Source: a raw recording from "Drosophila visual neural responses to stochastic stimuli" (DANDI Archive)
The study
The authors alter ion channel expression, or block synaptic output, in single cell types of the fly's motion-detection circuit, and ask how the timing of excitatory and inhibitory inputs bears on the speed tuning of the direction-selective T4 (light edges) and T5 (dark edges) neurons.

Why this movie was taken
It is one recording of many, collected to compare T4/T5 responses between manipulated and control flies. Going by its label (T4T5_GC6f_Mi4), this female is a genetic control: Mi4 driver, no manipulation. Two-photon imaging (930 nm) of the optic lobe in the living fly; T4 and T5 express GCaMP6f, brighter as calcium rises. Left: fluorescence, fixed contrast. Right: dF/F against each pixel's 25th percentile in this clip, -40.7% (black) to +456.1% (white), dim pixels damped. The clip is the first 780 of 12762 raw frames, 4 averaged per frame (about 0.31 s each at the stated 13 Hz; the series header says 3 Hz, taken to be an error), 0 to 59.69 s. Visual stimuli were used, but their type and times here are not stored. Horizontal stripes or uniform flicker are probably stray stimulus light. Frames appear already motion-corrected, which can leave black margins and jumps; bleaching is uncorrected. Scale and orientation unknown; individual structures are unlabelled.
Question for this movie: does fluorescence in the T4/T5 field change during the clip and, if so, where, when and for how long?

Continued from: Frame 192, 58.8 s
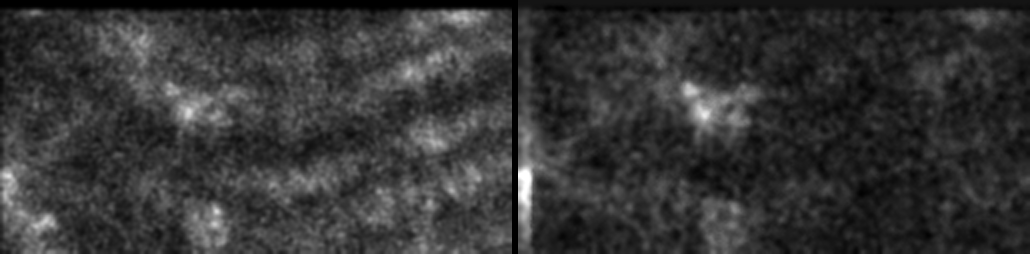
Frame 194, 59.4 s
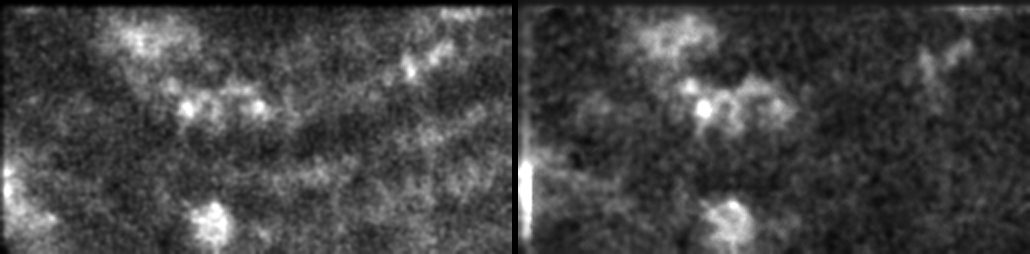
The fifth bout is still building as the clip nears its end, with T4/T5 calcium rising in three regions together. The inner focus of the main band climbs further, and its weaker branch lengthens until a separate focus appears at its far end by 59.4 s. An outer patch is clear at 59.1 s and widens by 59.4 s in both raw fluorescence and dF/F.

Across the gap, the rounded cluster brightens steeply in place, strengthening the case for input shared with the main band despite its later start. Recruitment follows the order of the first bout: the chain first, then the outer group and the rounded cluster, then the second focus. An edge crossing the columns in that bout's inward direction would explain this, while the early chain, which started first in the third bout too, seems to have its own input. Two small spots in the far part of the main band rise to nearly half the strength of the main focus, so they are probably active too, although depth may contribute. With no decay yet, this bout has lasted about two seconds and its full length is unknown.

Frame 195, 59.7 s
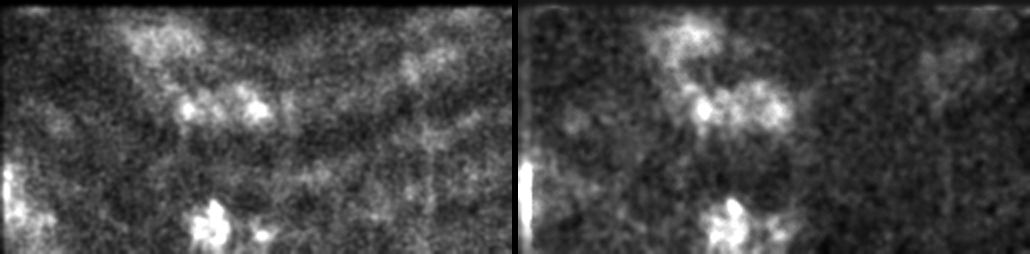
The fifth bout is still recruiting T4/T5 processes when the clip ends. In the main band, the inner focus holds its place and stays strong while the focus at the far end of its branch brightens, and the processes between them fill in. The outer patch strengthens on its inner side as its outermost part fades, the same inward handover as at 10.5 to 10.8 s, and now nearly reaches the main band. Across the gap, the rounded cluster brightens and its smaller neighbour appears in both raw fluorescence and dF/F. The pattern of activity now closely matches that at 10.8 s, so the first bout is being repeated. The far spots weaken while the rest brightens, a short response in their processes or a small depth change.

Over the minute, calcium rose in local bouts starting near 8, 22, 33, 48 and 57 s, each lasting about four to six seconds when complete. Bouts one, three and five came as stray light rose, two and four as it fell, and the same light course is seen in other flies. They are therefore visually driven, most likely by light edges and dark edges in turn; spontaneous firing cannot explain the timing, though weaker flickers between bouts may be spontaneous.

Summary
T4 and T5 axons report local motion to direction-specific lobula plate layers, and GCaMP6f shows when calcium enters their processes. Mi4 inhibition onto T4 should be intact in this control fly. After small, brief rises before 8 s, calcium rose in five local bouts, each tied to a change in stimulus light. As the screen brightened, the first (8.3 to about 14 s) and third (33 to 38 s) lit the main band and paired clusters across the gap, sweeping inward and then outward. As it darkened, the second (22 to about 27.5 s) and fourth (48 to 52 s) lit mostly other processes in several bands, again mainly inward and then outward. The fifth, from about 57.2 s, repeated the first and was still building at 59.7 s. Individual groups often faded within a second, as expected once calcium entry stops. Under steady light or darkness the terminals stayed mostly quiet. Light edges driving T4 and dark edges driving T5 in turn are the likeliest cause.

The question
Yes, T4/T5 fluorescence changes, in two separable ways. Local calcium bouts start near 8, 22, 33, 48 and 57 s and last about four to six seconds when complete. They are strongest at one end of the main band and in neighbouring bands, and in bouts one and three they also cross to or from the main band's far part. The frames at 11.4, 35.4, 48.6 and 59.7 s show them against rest at 0.0 s. Separately, the whole field rises by an equal amount in bands and gaps from about 8 to 11 s, stays high, falls between about 18 and 27 s, rises at 33 to 37.5 s, falls at 46 to 52 s and rises again from 57 s. This is stray stimulus light, not calcium, and it follows nearly the same course in four other flies examined, three of them controls. Weak patches outlast the second and fourth bouts. The bright strip at the field's margin at 59.7 s is probably a motion-correction artefact. The exact stimulus, layer identity and T4/T5 split remain unrecorded.

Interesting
First, bouts one, three and five use the same processes (map correlations 0.74 to 0.80), and so do two and four (0.69), while the two sets overlap little (0.10 to 0.28). The first set begins about 24.5 s apart, when light rises; the second comes when it falls. Alternating light and dark edges, seen mainly by T4 and T5, would explain this. Confidence that the bouts are visual is high, that they separate T4 from T5 moderate. The stimulus log could test it.

Second, recruitment along the main band ran inward in bout one and outward in bout three, with the same foci strong both times. An edge reversing direction explains the order, with good confidence. Strong responses both ways are puzzling, because one layer's terminals should prefer one direction. Mixed subtypes in the band, or edges that differed in other ways, could explain it. Layer markers and edges of known direction would help.

Third, the rounded cluster across the gap follows the chain at the main band's end by about one to two seconds in all three brightening bouts. Its recurrence and delay are fairly secure. Whether it is a second layer fed by nearby columns, other neurites or a cell body is not. Receptive-field mapping would help.

